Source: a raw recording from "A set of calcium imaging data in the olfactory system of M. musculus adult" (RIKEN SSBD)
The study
In vivo two-photon GCaMP imaging of the adult mouse olfactory system (sensory neuron cell bodies, their axon terminals in glomeruli, and mitral/tufted cells), comparing activity during nasal airflow with activity during odors at several dilutions.

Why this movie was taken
It is one recording of a series that also includes odor trials such as benzaldehyde 1:2000; here the stimulus is an increase in nasal airflow (rates unknown). It shows olfactory bulb glomeruli, with signal inferred to come from mitral/tufted cell dendrites; GCaMP variant and genotype are not given. Artificial sniffing, one cycle per 0.6 s (inferred). Stimulus times are not recorded; onset at about 43 s is inferred from sampled trials of the series, and the end is unknown. Both panels show the same 481 x 24 µm strip. Top: gray fluorescence, fixed contrast, lightly smoothed. Bottom: dF/F against the mean of 36-41 s, 4 µm blur: black no change, red +30%, yellow +80%, white +150% or more, blue -25%, cyan -50%. 256 frames, 0.109 s apart, each the mean of 3 scans, covering 36.0-63.9 s of a 70 s recording. No motion or bleaching correction, so tissue movement can mimic signal changes. No glomerulus is labelled, and the recording was not chosen for its content.

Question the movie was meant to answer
Does calcium signal in this strip change when nasal airflow is increased, and if so where, when and in which direction?

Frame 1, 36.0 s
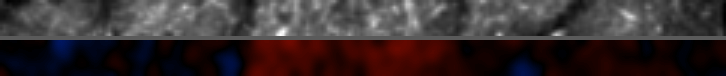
Each glomerulus in the olfactory bulb gathers axons from sensory neurons carrying one receptor type, which release glutamate onto the apical dendritic tufts of mitral and tufted cells. Periglomerular and other interneurons inhibit both sides of that synapse. GCaMP, inferred to lie in the tufts, brightens as calcium enters during depolarization and spiking. In other work, sensory neurons differ in mechanosensitivity by receptor type, and airflow alone activates sensory axons in about half of glomeruli [PMC13116878], so air alone can drive some of them. Here, airflow will be raised to ask which tufts are excited, which are suppressed, and when.

The strip is now in its pre-stimulus state, with artificial sniffing probably continuing. Mottled neuropil with brighter dendrite-like profiles is divided by dark gaps, probably glomerular borders or vessels, into several likely glomeruli. The tufts in the broad central territory already sit about 8% above their own 36-41 s mean, while the neighbors average close to theirs. Because the rise fills the territory and largely stops near its dark borders, it suggests shared input, perhaps sniff-locked or spontaneous. The small dips elsewhere are weak and could be noise or tissue movement; one frame cannot establish inhibition.

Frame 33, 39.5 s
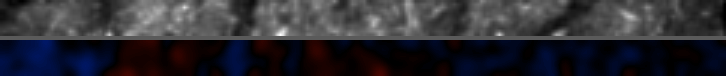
The bulb is still in its pre-stimulus state, but its glomeruli are already following a steady rhythm of one calcium cycle per 0.6 s, the presumed artificial sniff. The near part of the central territory shows it best: its tufts crest about 7% above their mean at 36.6, 37.2, 37.8, 38.4 and 39.0 s and fall to about -5 to -9% between. Each inhalation probably brings a glutamate burst from the sensory axons, which may be excited by the moving air itself.

A slower fluctuation rides on this in the end tufts, whose crests reach +10 to +14% at 36.8 and 37.4 s, then stay at or below about +3%, with troughs near -10% at 38.3 and 38.8 s. The bright neighbor rises about 5% near 37.8 s and sinks about 7% near 38.7 s. These changes fill single territories and stop at the dark borders, so they probably reflect input or spontaneous bursting shared within one glomerulus. Lateral landmarks hold within about 0.1 µm, too little to create the rhythm. The dips need not be inhibition, because the reference mean includes the crests. Any airflow response must exceed this baseline rhythm.

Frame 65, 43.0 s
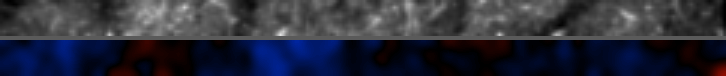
The glomeruli reach the inferred airflow onset without a response: each keeps its sniff rhythm at an unchanged size. Tufts in the near part of the central territory still swing between about +5 to +8% and -6 to -10% every 0.6 s, and their low at 43.0 s is an ordinary trough. The end tufts crest at about +3 to +6% at 39.8, 40.4, 41.0 and 41.6 s, roughly 0.15 s after the central tufts, and fall to -6 to -10% between, so they are cycling and not lastingly depressed.

The territory beyond the central one follows about 0.2 s behind the central tufts with a smaller swing. It has one larger crest, near +10% at 41.7 s, and a low of -7% at 42.5 s, probably cycle-to-cycle variation in sensory drive. The bright neighbor makes only small excursions, up to about +7% on its side facing the end tufts. Different phases in adjacent territories argue against bleaching or a shared brightness change. They probably reflect when each receptor type's axons are excited within the sniff, further shaped by local inhibition.

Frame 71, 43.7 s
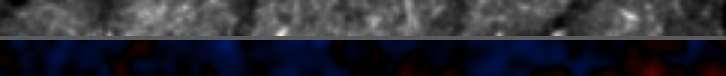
The glomeruli still show no airflow response up to 43.7 s, completing one more ordinary sniff cycle. In the near part of the central territory, tuft calcium climbs from about -10% at 43.0 s to +4% at 43.2 s, then falls to -8% by 43.5 s. The far part crests at about +5% near 43.3 s, while the end tufts are lowest, about -10%, at 43.1 s as the central tufts rise, and recover only to -3% by 43.3-43.4 s.

This probably reflects sensory axons delivering glutamate in a burst with each inhalation, at a phase set by each glomerulus's input and local inhibition. The end tufts' delay repeats that of earlier cycles, so it is a stable property of this strip. The far part's 0.1 s delay here does not: over the preceding cycles the two central parts crest together, with the far part swinging less than half as much. That difference in size suggests they differ in sniff drive and may be separate glomeruli. The territory-bound phases argue against a uniform brightness artifact, and lateral tissue pulsation is negligible.

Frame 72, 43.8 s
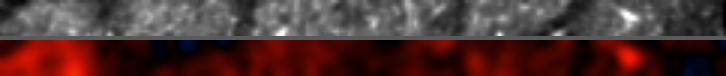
The end tufts now show the first calcium rise that exceeds the baseline fluctuations. Within about 0.1 s they go from slightly below their mean to about +20%, reaching +25-30% in places, and a bright dendrite-like profile near the far end rises with them to about +20-30%. This fits the inferred airflow onset: faster air probably recruits mechanically sensitive sensory neurons more strongly and synchronously, and their converging axons depolarize the tufts of a glomerulus together.

The near part of the central territory and the territory beyond it rise only about 10%. The near part's crest falls 0.6 s after the one at 43.2 s, where the next sniff-locked burst is expected, so it is not yet evidence of an airflow response, although it is larger than any earlier crest. The bright neighbor lags: most of it averages about +3%, and its central-facing edge is only beginning to lift, near +7%, despite lying in the territory beside strongly excited tufts. That argues against a uniform brightness change, though axial movement could still contribute, especially at the compact profile. One moment cannot yet show a sustained response.

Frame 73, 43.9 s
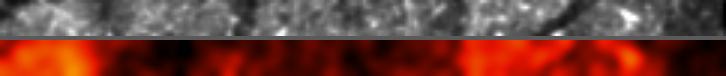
The airflow response is now spreading across several territories: in the one beyond the central territory, tuft calcium jumps within about 0.1 s from roughly +10% to +30-35%, well above its baseline swings. Its small rise at 43.8 s now looks like the foot of this response. The end tufts keep climbing to about +40-50%, strongest beside their bright neighbor. The far-end dendrite-like profile reaches +30-40% and the neuropil around it about +20%, so the far end responds as early as the end tufts.

The central territory stays near +7-10%. Most of the bright neighbor is only 5-8% above its mean, but its central-facing edge has doubled its lift to about +16%. This selectivity favors glomerulus-specific input, probably from sensory axons whose neurons differ in mechanical sensitivity, over a uniform brightness change. The lag of just under 0.1 s between the end tufts and the territory beyond the central one resembles the small lag between their sniff rhythms before onset, so it may simply reflect each glomerulus's usual timing. It is at the limit of the time resolution. Landmarks hold laterally, though axial movement is not excluded.

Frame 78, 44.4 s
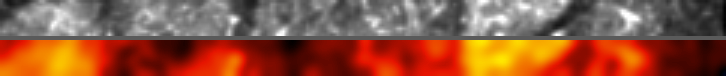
The airflow response has strengthened into a sustained excitation that differs between glomeruli. The territory beyond the central one climbs from about +31% to nearly +60% by 44.1 s and +63% by 44.4 s, while the end tufts reach about +50% with a slight sag at 44.3 s. The far-end profile rises to about +43% and its surrounding neuropil to +28%. Overlapping bursts of sensory glutamate probably add faster than tuft calcium clears. The second responder has overtaken the first, so weaker drive is an unlikely reason for its later start.

Recruitment is also widening: tufts along the central-facing edge of the bright neighbor rise to about +38%, the rest of that neighbor to +16-19%, and those in the far part of the central territory to about +28%. Slower, weaker drive or spread through local circuits could explain these.

The near part of the central territory stays mostly rhythmic. It returns to about its mean at 44.2 s, one presumed sniff after its last trough, and crests at +13% by 44.4 s. That trough is shallower than the usual -8%, so airflow probably excites this part weakly too; there is no sign of lateral inhibition here. Its divergence from the far part supports two glomeruli.

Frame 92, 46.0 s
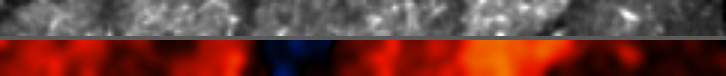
The airflow response passes its peak and partly relaxes, at a different rate in each glomerulus. Averaged over the territory, tufts in the strongest responder reach about +70% at 44.7 s and still hold +41% at 46.0 s, whereas the end tufts fall from about +59% to +22%. The far end relaxes fastest: its neuropil drops from +31% to about +7%, and the dendrite-like profile from +45% to +13%. Such unequal decay argues against bleaching. Sensory neuron adaptation, which dominates glomerular habituation to prolonged odor in other work [PMC4585128], and GABA-B inhibition of sensory terminals [PMC10733964] could each reduce glutamate release.

The far part of the central territory peaks latest, at +37% near 45.0 s, with sniff-spaced crests of about +30% thereafter. The bright neighbor's central-facing edge falls only from +40% to +28%, so the weaker recruits do not simply fade first; the rest of the neighbor peaks near +20%.

The near part of the central territory swings between about +13% crests and troughs just below its mean, 0.6 s apart. Before onset it swung between +7% and -8%, so airflow has raised the whole cycle slightly. This is weak excitation and not airflow-evoked suppression.

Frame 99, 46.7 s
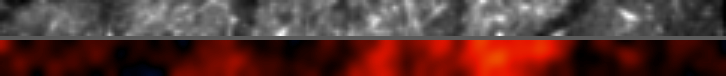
The glomeruli are following the sniff rhythm on top of the fading airflow response, in the same order as before onset. Calcium in the near part of the central territory climbs from just below its mean at 46.0 s to +14% at 46.2 s, then returns to -4% at 46.6 s. The far part peaks with it at about +31% and falls to +14% by 46.6 s. The end tufts and the strongest responder crest at 46.4-46.5 s, at roughly +20% and +48%, as the central tufts fade.

Each inhalation probably drives a fresh glutamate burst. In other work, inhalation-linked glutamate transients differ in latency between glomeruli [PMC8059884], and mitral and tufted cells prefer different sniff phases [PMC7378796]; either could set these delays. The opposing phases argue against shared brightness change, and lateral tissue motion at the sniff rate is negligible.

At a similar phase one cycle apart, 46.1 and 46.7 s, the strongest responder slips from about +37% to +29% and the end tufts from +15% to +7%, so the slower decline is real.

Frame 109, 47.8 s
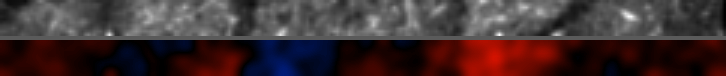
The airflow response keeps relaxing while the sniff rhythm continues in every responding glomerulus. The strongest responder's crest falls from about +31% near 46.9 s to +24% at 47.5 s, reaching +18% by 47.8 s. The end tufts crest at +17% at 46.9 s and +13% at 47.6 s, dropping to about +5% between. The far part of the central territory crests at +21% and then +17%, and its fall to +5% at 47.8 s is a sniff trough, not loss of its response. Declining sensory drive or stronger feedback inhibition probably shrinks each burst; release is still pulsed with every presumed inhalation.

The near part of the central territory crests at 46.8 and 47.4 s at about +13 and +11% and dips to about -3 to -5% at 47.2 and 47.8 s, with the end tufts cresting slightly later. These troughs are shallower than those before onset, so they do not show suppression.

The far-end dendrite-like profile also pulses, from about +17% at crest to +3% at trough, in step with the sniff. Its rhythm fits dendrites within a sniff-driven glomerulus better than a steady local elevation; small movement could exaggerate it.

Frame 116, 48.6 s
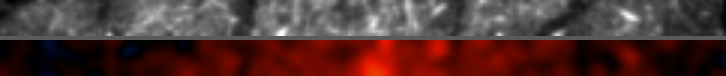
The far part of the central territory fires a fresh, larger sniff burst on top of its fading response. Its tufts crest at about +12% near 48.0 s, fall to +5% at 48.4 s, then reach +20% at 48.6 s, with one patch at +30-40%. Stronger sensory input or weaker local inhibition in that cycle could explain this, and local tuft spiking or slight axial movement could add to the patch.

The far part is already rising at 48.5 s, while the near part is still about at its mean before it jumps to +13% at 48.6 s. This one-frame difference favors separate glomeruli only weakly, because over many cycles the two parts crest together; their unequal airflow responses are better evidence.

The end tufts remain out of phase with them, cresting near +15% at 48.3 s and falling to about +1% by 48.6 s. The strongest responder eases from about +18% at its 48.3 s crest to +12%, its usual trough. That crest is below the +24% of 47.5 s, consistent with partial relaxation, although bursts vary from cycle to cycle.

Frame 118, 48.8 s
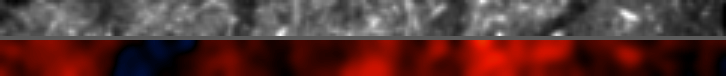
The next sniff-driven burst passes along the strip, reaching the two strong airflow responders after the central glomeruli. As the near part of the central territory falls from about +13% to +6% and the far part from +20% to +14%, the end tufts climb from near their mean to +14%, and the strongest responder rebounds from about +12% to +23%. The roughly 0.2 s lag repeats the order present since before onset, probably because sensory input and local inhibition differ between glomeruli. Airflow has therefore enlarged the responders' calcium without changing their place in the sniff.

The strongest responder's crest is now less than half its +48% at 46.5 s, the fair measure of its relaxation.

The bright neighbor's side facing the end tufts dips only 2-3% below its mean as they rise, while its central-facing edge stays about 12% elevated. This side swung opposite to the end tufts, by a similar 3%, before airflow excited them, so its own sniff phase is the simpler account. Interneurons driven by active neighbors could still contribute, but the dip has not grown with their excitation.

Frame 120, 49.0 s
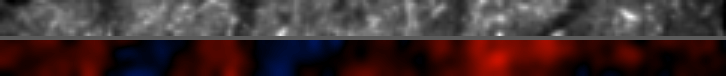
The central glomeruli are between sniff-driven bursts while the airflow responders start down from their later crest. Tufts in the far part of the central territory lose their burst quickly, from about +14% to +5% in 0.2 s, and the near part sinks from +6% to about -3%, 0.6 s after its previous trough. The strongest responder eases from about +23% to +15%, and the end tufts from +14% to +7%. Glutamate release has probably paused and calcium is being cleared from the tufts, perhaps hastened by local inhibition; the far part's low is a cycle trough rather than loss of its response.

The bright neighbor's side facing the end tufts stays only 2-3% below its mean, as at this phase in other cycles. That suits an opposite sniff phase, and so small a dip cannot show lateral inhibition. Its central-facing edge stays near +10-14%, so that edge, which responded more strongly to airflow, may belong to a separate glomerulus.

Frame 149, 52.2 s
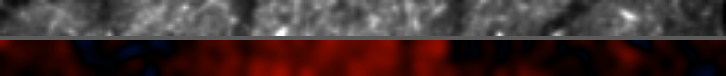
The airflow response settles into a low plateau while every glomerulus keeps its sniff rhythm. The strongest responder crests at about +23% at 49.5 s and then at a steady +15-16% near 50.0, 50.8, 51.3 and 51.9 s, easing to between +2 and +9% after each. The end tufts crest at +16% at 49.5 s and at about +9-12% afterward, falling to between +2 and -4% in their troughs. Early adaptation or feedback inhibition has probably reached a balance with continuing sensory drive, as the crests fade little after 50 s.

The near part of the central territory crests at about +10 to +15% and dips to between -2 and -5% in each cycle, with the far part at +9-13% in step. At 52.2 s the central tufts are at a crest and the strongest responder, at +2%, is at its trough. That pairing is the usual sniff order, not a handover of activity between glomeruli.

The bright neighbor's side facing the end tufts dips by 1-4% once per cycle, in opposition to them, so it is a rhythmic trough; sniff-timed lateral inhibition would look the same but would be expected to be weaker before onset, and the swing is not.

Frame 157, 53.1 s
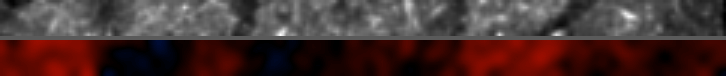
The sniff rhythm still drives the two airflow responders after the central glomeruli, with uneven strength from cycle to cycle. As the near part of the central territory falls from about +12% to -6% at 52.6 s, the end tufts crest near +12% at 52.4 s, fade to their mean by 52.7 s, and reach +14% at 53.1 s. The near and far central tufts recover together in between, to about +12 and +11% at 52.7-52.9 s, and are falling again by 53.1 s.

The strongest responder reaches only about +6% at 52.5 s but +15% at 53.1 s, so the first is one weak burst and not the end of its response. The second matches its crests since about 50 s, which means its airflow-evoked calcium has stopped relaxing and is holding a plateau. Variable sensory drive or local inhibition could set each burst's size.

The bright neighbor's side facing the end tufts sits 1-2% below its mean at both end-tuft crests, consistent with an opposite input phase; so slight a dip gives lateral inhibition little support.

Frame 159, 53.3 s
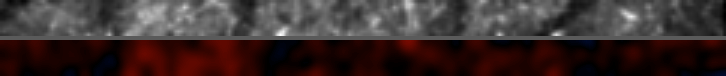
The bright neighbor now fires its own sniff burst as the end tufts shut down. Its tufts facing the end territory rise from just below their mean at 53.1 s to about +7-8% by 53.3 s, one of its larger crests, while the end tufts fall from +14% to +3%. Because this rise overshoots the mean and falls where the neighbor crests in other cycles, a sniff-driven input at its own phase is a better account than simple release from lateral inhibition, although rebound after inhibition or small axial movement could contribute. The neighbor's central-facing edge was already elevated at about +8% and stays near +10%, so the rest of the territory briefly catches up with it; a separate glomerulus there remains possible.

The near part of the central territory dips to about -3% at 53.2 s, one presumed sniff after its 52.6 s trough, and is above its mean within 0.1 s. The strongest responder slides from its +15% crest to +5%, probably as glutamate release pauses and calcium clears. These opposing changes continue the sniff rhythm and do not show a new airflow response.

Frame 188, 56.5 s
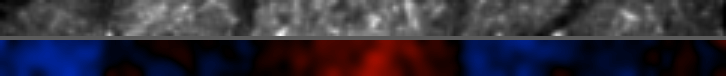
The two airflow responders abruptly lose their excitation near 56 s. Until then the sniff-driven plateau holds in the strongest responder, whose crests reach +13 to +18% up to 55.5 s, while the end tufts' crests shrink from about +9% to +4-6%. The bright neighbor's central-facing edge gives up its last lift between 55.0 and 55.5 s. From 56.1 s the responders miss their next burst and fall through baseline together, the strongest from about +5% to -7% and the end tufts from their mean to about -12% by 56.4 s.

The near part of the central territory continues its rhythm at 0.6 s, cresting at +8% at 55.8 s and +5% at 56.5 s, and the far part still crests at +13 and +10%. So sniffing goes on, and the change is glomerulus-specific.

In the benzaldehyde trial of the same strip, most territories lose their response between about 55.4 and 56.3 s, so the airflow probably also returned to its lower rate then. Removal of mechanical drive from adapted sensory neurons is a likely cause; feedback inhibition is possible. Bleaching cannot explain a drop in half a second confined to some territories.

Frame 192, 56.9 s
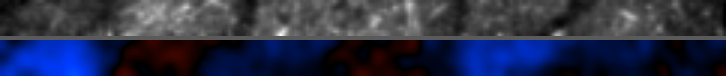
The two airflow responders sink further instead of producing the burst that usually follows the central crest. As the near part of the central territory falls from about +5% to an ordinary trough of -9% at 56.8 s, and the far part from +10% to its mean, the end tufts deepen from about -11% to -19% and the strongest responder from -7% to -14%. In earlier cycles these two crested 0.15-0.3 s after the central tufts. Staying low through that phase shows this is more than a sniff trough.

Sensory drive to these glomeruli has probably dropped, most simply because the airflow has just been reduced while their axons remain adapted; lingering feedback or lateral inhibition could also suppress the tufts. In other work, suppressive calcium responses of mitral/tufted cells to odor were nearly always matched by reduced glutamate input [PMC8059884], which favors the first account. The bright neighbor, at about +2-3%, is unchanged, against uniform bleaching. Lateral landmarks have moved only about 0.2 µm, less than their size suggests could matter, though axial movement remains possible. Recovery over the next cycles would help separate these.

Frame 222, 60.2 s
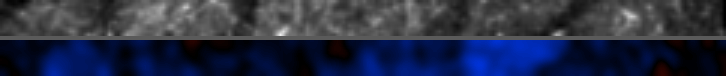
The two airflow responders stay below their pre-stimulus level for more than 3 s while sniffing continues. The strongest holds between about -13 and -19%, and its sniff swing shrinks to less than half its pre-stimulus size. The end tufts still pulse, reduced by about a third, with troughs near -20% at 57.6 s and crests that lift from -15% at 57.2 s to -6% at 60.2 s, a partial recovery.

The near part of the central territory keeps swinging from about +3 to +6% down to -9% every 0.6 s, nearly its pre-stimulus range, and the bright neighbor pulses at its own phase. So the sniff drive itself has not stopped; the loss belongs to the glomeruli that airflow had excited most. Adapted sensory axons or lingering inhibition could reduce both the mean calcium and each burst there.

Bleaching cannot account for it, since the strip's other territories are little changed and the end tufts recover. The tissue creeps sideways by about 0.6 µm, mostly after 57.4 s, once the responders are already low, so this drift did not start their loss. An accompanying axial shift could affect later values, including the far central tufts' slide to about -8%.

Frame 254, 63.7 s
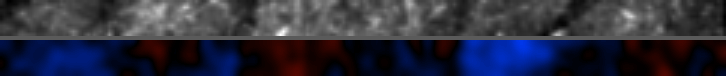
The glomerulus that responded most strongly to airflow is still below its pre-stimulus level, now about 7 s after first dropping, while the end tufts recover further in step with the sniff. The strongest responder moves only from about -17% to -13 or -15%. The end tufts crest at -3 to -4% at 61.4 and 62.0 s and fall to -9 to -16% between, so most of their deficit closes at each crest, though the last troughs deepen again.

The near part of the central territory still cycles, between about +3 to +5% and -10%, and the bright neighbor and far-end neuropil average within a few percent of their means. This argues against general bleaching and shows that sniff drive persists.

The deepest losses follow strong excitation, but not in proportion: the bright neighbor's edge and the far-end profile rose about 40-45% with airflow and lose only a few percent. In the benzaldehyde trial, moreover, the same strongest responder rose similarly yet dipped only about 5% afterward. Tuft excitation alone, as in a calcium-activated afterhyperpolarization, therefore does not explain the loss. Adaptation of its sensory neurons to airflow fits better, with feedback inhibition or local axial movement unresolved.

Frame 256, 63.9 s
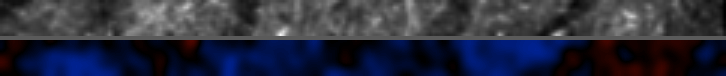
The central glomeruli still follow the sniff rhythm as the view ends. Tufts in the near part of the central territory fall from about +4% at 63.7 s to -5% at 63.9 s, on the way from a crest to their next trough. The far-end neuropil and profile sit near or just above their means meanwhile, against a uniform dimming.

The strongest responder eases from about -14% to -9%, perhaps a small sniff-driven input, and the end tufts average about -6%. Both remain below their pre-stimulus mean, so adaptation or lingering inhibition could still be acting. The recording runs on to 70 s, so full recovery cannot be judged here.

Overall, raised airflow probably excited two glomeruli strongly within a second of inferred onset, with the far end and one edge of the bright neighbor less so, on a sniff rhythm that was present throughout. After excitation ended near 56 s, the two strong responders lost calcium below baseline. The timing fits airflow returning to its lower rate; the cellular cause, and any contribution of axial movement, remain unresolved.

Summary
Each glomerulus pools axons from sensory neurons sharing one receptor type. These axons release glutamate onto mitral/tufted dendrites, while local interneurons restrain both sides of the synapse. GCaMP, inferred to lie in those dendrites, reports their calcium.

A 0.6 s rhythm, probably the artificial sniff, runs through the whole movie. Before onset it swings the near central tufts by about 14 percentage points and the end tufts by about 10, each territory at its own phase. From 43.8 s the end tufts and the far end rise, followed within about 0.1 s by the territory beyond the central one. Averaged over each territory, they reach about +59%, +31 to +45% and +70% by 44.8 s. The bright neighbor's central-facing edge (+40%) and the far central tufts (+37%) join more slowly; the rest of that neighbor rises about 20%.

The responses relax unequally to a low, sniff-modulated plateau by about 50 s. Near 56 s the two strong responders fall abruptly below baseline, to about -15 to -20%. The end tufts recover partly; the strongest responder is still at -9% at 63.9 s. Adaptation, inhibition or return to weaker airflow could explain that loss.

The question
Yes, for this trial: tuft calcium increases with the presumed airflow step in most of the strip, far above 36-43 s variability, beginning at 43.8 s. The response is excitatory and differs between glomeruli; the near central part gains only about 6% on average, mainly as higher sniff crests and shallower troughs.

No territory shows sustained suppression during the response. Calcium falls below baseline in the two strong responders only from about 56 s, when the benzaldehyde trial of the same strip also loses its response, so it probably follows airflow offset. Lateral drift (about 0.6 µm) develops mostly after that fall, and other territories hold, so bleaching or drift is an unlikely cause; axial movement is not excluded. One trial with inferred stimulus times cannot prove causation or reproducibility.

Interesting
1. Each territory keeps its own sniff phase. The end tufts and the strongest responder crest about 0.15 and 0.2 s after the central tufts before, during and after the airflow response, so airflow changes size without changing order. In the benzaldehyde trial the baseline lags are similar, but during odor the end tufts crest with the central ones. Phase might therefore help separate odor from airflow. Fairly sure of the lags, less of their cause or meaning. Test: record pump phase, vary flow and odor separately, and image axon terminals and tufts together.

2. The strongest responder is excited about equally by airflow and by benzaldehyde here (peaks near +70%), yet sinks to about -15% after airflow and only about -5% after odor. That suggests adaptation of its sensory neurons to mechanical drive rather than a simple after-effect of tuft excitation. Low to moderate confidence: one trial each, and the focal plane may have shifted late. Test: repeat trials with known offset, a calcium-insensitive red marker and terminal imaging, with and without GABA-B block.

3. The bright neighbor dips by a few percent as the end tufts crest. The swing is as large before airflow as during the response, so an opposite input phase is more likely than lateral inhibition driven by the end tufts. Moderate confidence. Test: activate the end glomerulus alone optogenetically, with and without local GABA block.

